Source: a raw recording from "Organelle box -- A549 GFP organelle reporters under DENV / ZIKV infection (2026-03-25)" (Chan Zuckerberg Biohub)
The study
Live A549 human lung adenocarcinoma cells, each well carrying one GFP-tagged organelle marker, were imaged in 3D every 6 h under four conditions: two uninfected replicate wells, Dengue virus and Zika virus. The record lists 9 Zika, 9 Dengue and 17 uninfected fields with this marker.

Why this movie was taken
It is one field of the Zika well, D4, from a collection covering several markers and conditions; it was not chosen for what it shows. Left: GFP-tagged SLC3A2, a plasma membrane marker, as a maximum projection that may not span the cells' whole depth (gamma 0.7, fixed contrast; the brightest parts can saturate). Right: label-free phase reconstructed from brightfield, one plane. Scale 0.353 µm per pixel. There are only 4 frames, at 0, 6, 12 and 18 h after the first; filming began a few hours after virus was added, and the dose is not given. No channel reports which cells are infected. Cells can move, divide or detach unseen between frames. Bleaching, drift and focus are uncorrected. Fields of one well may overlap and are not independent replicates.

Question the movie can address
Do the distribution or brightness of the SLC3A2 signal, or the shape, number and arrangement of the cells, change over 18 h in a Zika-exposed well, and how does this compare with the uninfected and Dengue fields?

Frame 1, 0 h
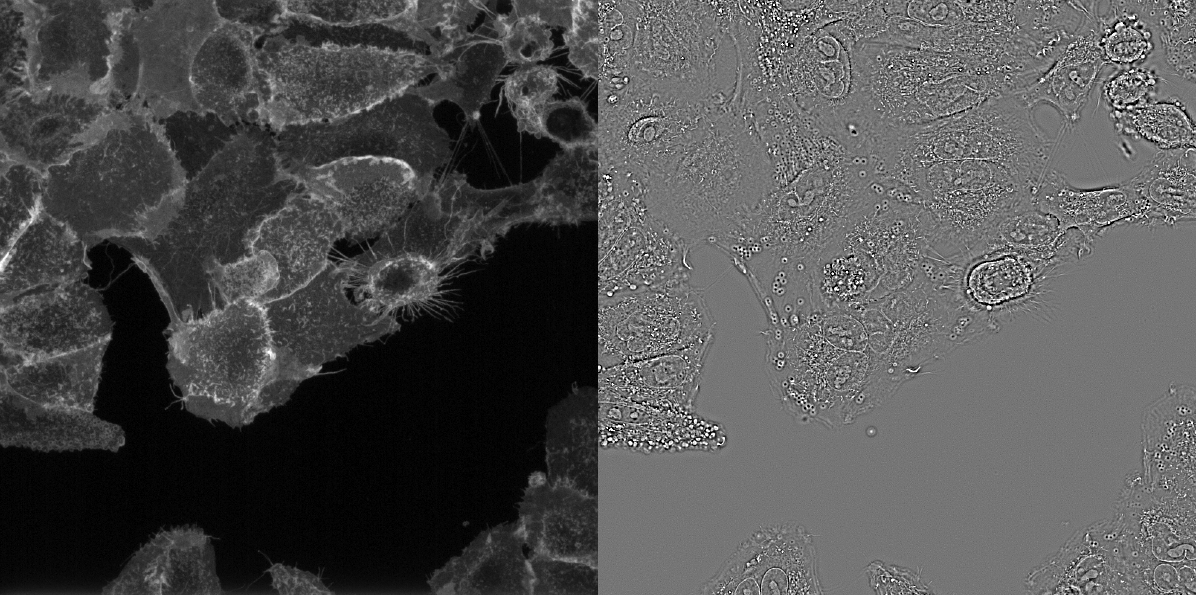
SLC3A2 (CD98hc) is a single-pass glycoprotein that partners with amino acid transporters such as LAT1 and xCT, bringing them to the cell surface, and it also binds integrin β subunits, linking nutrient uptake to adhesion. It is made in the ER and trafficked through the Golgi. Zika virus, in other work, translates its genome and builds replication compartments on ER membranes, so infection could alter the marker's supply or, later, cell shape and attachment. The movie can test for such changes but cannot show which cells are infected.

A few hours after virus addition, most A549 cells are still well spread, forming a patchy epithelial sheet beside bare substrate. SLC3A2 outlines their borders and free edges and covers their surfaces with short specks and rods, probably microvilli; phase shows nuclei with nucleoli and granular cytoplasm. Its level differs between neighbours, probably from uneven expression or cell height. Thin membrane strands span a gap between cells.

A few cells are rounded. One at the sheet's edge bristles with fine fibres, probably retraction fibres left as it pulled in, or filopodia; its dark centre may reflect incomplete depth coverage. Others nearby carry bleb-like protrusions. Mitosis, poor attachment, stress or early death could each explain them, so they are not evidence of infection.

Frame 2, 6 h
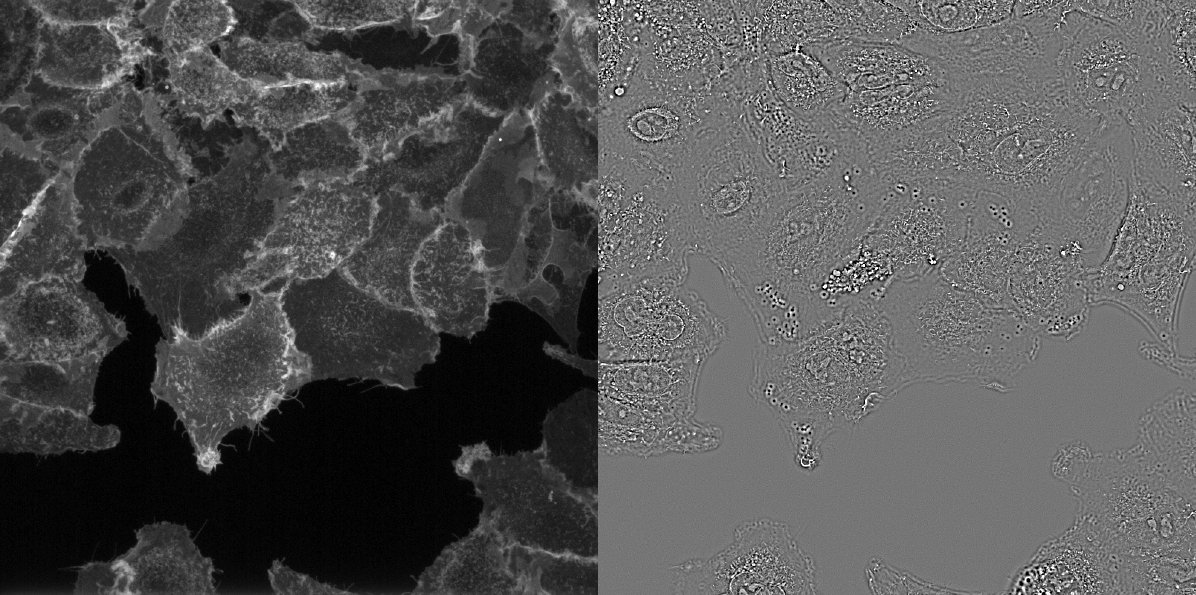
The A549 cells are remodelling an intact sheet rather than losing it, and bare substrate shrinks from about 36% to 25% of the field. Flat cells with ordinary SLC3A2 borders now occupy the places of the bristling edge cell and the rounded cells beside the gap, and the strand-crossed gap is covered. The rounded cells may have finished mitosis and respread; the two flat cells sharing a curved border could even be daughters. Detachment and replacement by migrating neighbours fits equally well, since six hours went unseen.

Deeper in the sheet, a broad cell with no internal border has given way to two cells divided by a bright, straight SLC3A2 border, each with its own nucleus, so it probably divided.

One edge cell has drawn out to a narrow SLC3A2-rich tip packed with vesicle-like bodies in phase, either a retracting tail or a protrusion. It contains two nuclei, or one deeply cleft nucleus, without a border between them, as at 0 h. Across the clearing, another cell extends a ruffled lobe, so adhesion and motility persist.

SLC3A2 remains at borders and on microvillus-like projections, without general dimming or shift inward. A coarse, granular cell within the sheet may be stressed, but it was already coarse at 0 h. None of this identifies infection.

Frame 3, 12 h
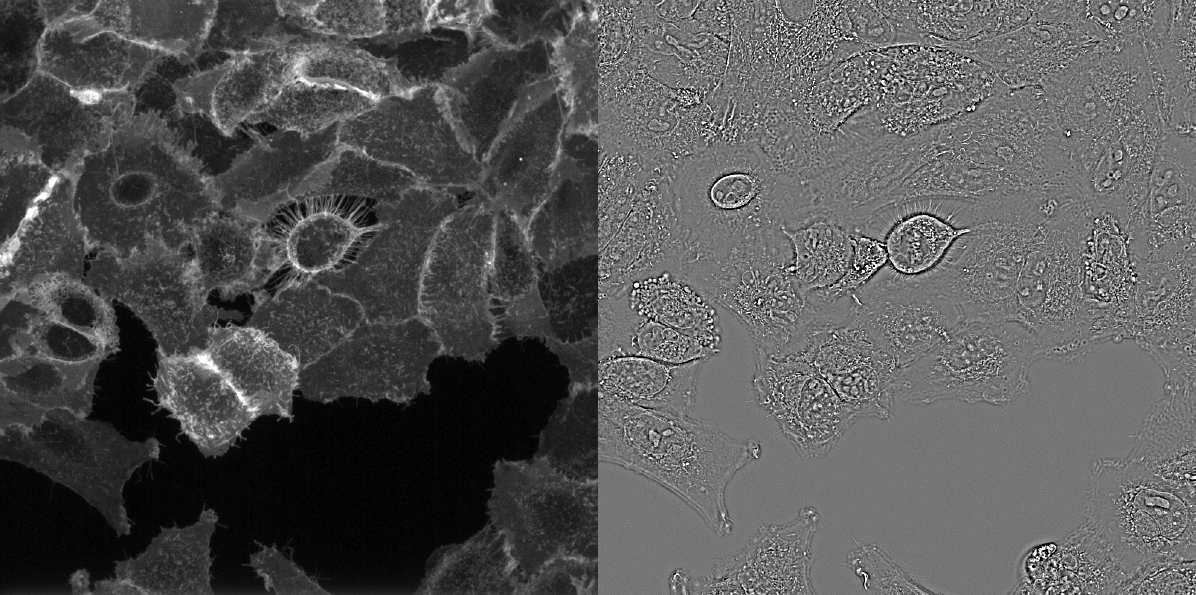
The A549 cells keep dividing while the sheet holds together. Inside it, a cell has rounded to an oval, tethered by radial SLC3A2-coated fibres, and phase shows a dense bar about 11 µm long across its clear centre, most simply a metaphase plate seen edge-on. The fibres are then mitotic retraction fibres, which in HeLa cells keep small integrin adhesions that hold the rounded cell in place (PMC9106588). There is no DNA marker to confirm the plate.

The edge cell that had drawn out a tip has been replaced by two compact cells sharing a straight, SLC3A2-rich border. They may be its daughters, but the earlier cell already showed two nuclear outlines, so two closely joined cells could instead have compacted and steepened their border. At the left edge, another pair with blebbed margins stands where a cell with a deeply folded nucleus had been, and may also have just divided. The small, coarse, angular cell beside the oval one is probably the coarse cell seen earlier, so its state is not new.

One flat cell's nucleus is now sharply outlined and ringed by SLC3A2. At about 17 by 12 µm with clear nucleoli, it is no smaller than at 6 h, when a faint ring was already present, so the membrane is probably draped over a nucleus that bulges above a thin cell. SLC3A2 still marks borders and projections, with no field-wide internalisation. Division neither shows nor excludes infection.

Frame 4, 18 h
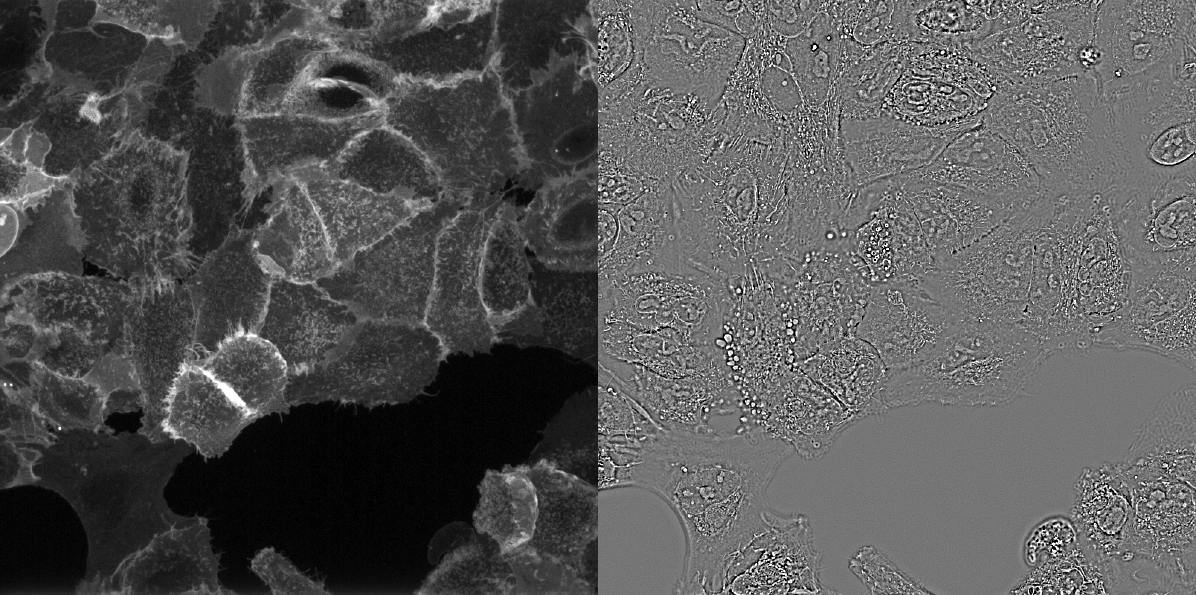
The A549 cells complete divisions and go on closing gaps. Where the oval cell with its plate-like bar stood, two cells share a straight SLC3A2-lined border lying where the bar had been and running close to its direction. That is what cytokinesis across a metaphase plate would leave, although the division was unseen and coarse bodies hide the nucleus of one partner. At the lower-right clearing, a flat cell has been replaced by two compact cells with a curved shared border, possibly another division. The blebbed pair's area now holds flat cells, and the neighbouring gap has shrunk from roughly 960 to 140 µm².

The edge pair remains compact after six hours. Its shared border is saturated in the recording, so its protein level cannot be judged; apposed, steep membranes would brighten it. The pair deeper in the sheet also persists and has dark centres, probably because its tops rise beyond the recorded depth.

The sharply outlined nucleus is now more elongated, about 20 by 12 µm, and has lost its SLC3A2 ring, which argues against lasting shrinkage.

Round bodies, possibly blebs, vacuoles or debris, line cell margins near the edge pair, and the small coarse cell probably persists as the vacuolated body beside the new border. A coarse, rounded body with a smooth, dim SLC3A2 outline juts into the lower-right clearing and may be a large bleb or a dying cell. SLC3A2 otherwise stays on borders and projections without field-wide loss, and nothing here points specifically to Zika.

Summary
SLC3A2 carries amino acid transporters to the plasma membrane and binds β integrins, so its GFP tag outlines A549 cell surfaces, borders and projections. At 0 h, most cells form a spread sheet beside bare substrate, while a few are rounded, blebbed or fringed with fibres. By 6 h, flat cells occupy those places and have covered a strand-crossed gap; respreading or replacement by neighbours could explain this. Deeper in the sheet, two cells with a straight border replace one broad cell. By 12 h, two compact cells stand where a tapered edge cell had been, and inside the sheet another cell has rounded on SLC3A2-coated retraction fibres with a metaphase-like plate visible in phase. By 18 h, two cells share a border where that plate lay, and spreading has nearly closed the gap at the left. Some coarse, rounded cells may be stressed, at least one of them since 0 h. Throughout, SLC3A2 stays mainly at borders and projections, and cell cover rises from about 64% to 82% of the field.

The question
Cell shape and arrangement change, but nothing specific to Zika stands out. SLC3A2 shows no field-wide loss or internalisation: its mean level over the cell area stays within about 7% of the starting value and ends about 4% higher. One cell almost certainly divides between 12 and 18 h, and other pairs probably arise by division, although some of their predecessors already showed two nuclear outlines. Three uninfected fields from two wells show the same fibre-tethered rounded cells, blebbed cells and compact pairs; their signal rises by 11 to 20% and their cover climbs from 47–63% to 89–94%. A second Zika field reaches 90% cover with a 15% rise in signal. A Dengue field goes from 60% to 75%, with a 6% rise. This field fills in less than the uninfected ones, but starting layout differs, starting brightness differs more between fields than it changes within them, and single wells and few fields cannot assign this to virus. Cells were not counted, and infection of individual cells is unknown. In other work, wild-type A549 cultures given a low Zika dose kept their confluency for six days (PMC7349056), so 18 h without collapse does not exclude infection.

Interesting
1. The edge pair keeps an intense, straight SLC3A2 border from 12 to 18 h. Steep apposed membranes are the likeliest cause; local retention of SLC3A2 with adhesion partners is possible, and saturation hides its true level. The earlier cell's two nuclear outlines leave open whether the pair are daughters or two cells that compacted. Confidence is high for persistence, low for origin and mechanism. Compare a neutral membrane dye, E-cadherin and a DNA marker in 3D.

2. Round bodies in phase are probably of more than one kind. On a cell tail at 0 h and the blebbed pair at 12 h they coincide with raised SLC3A2, which fits surface blebs; the longest string near the edge pair at 18 h shows no such match and could be vacuoles, lipid droplets or debris. Their early presence, and similar bead-covered cells in uninfected fields, argue against a Zika-specific effect. Confidence is moderate for blebs, low for the rest; use lipid and endolysosomal dyes and viral-antigen staining.

3. The SLC3A2 ring around one sharply outlined nucleus is faint at 6 h, clear at 12 h and gone by 18 h, while the nucleus does not shrink. Other nuclei show similar outlines at 0 and 18 h. Membrane draped over a bulging nucleus is the likeliest cause; ER-held protein is possible. Confidence is moderate that the nucleus is not condensing and low for the cause; image the full depth more often with ER and DNA markers.

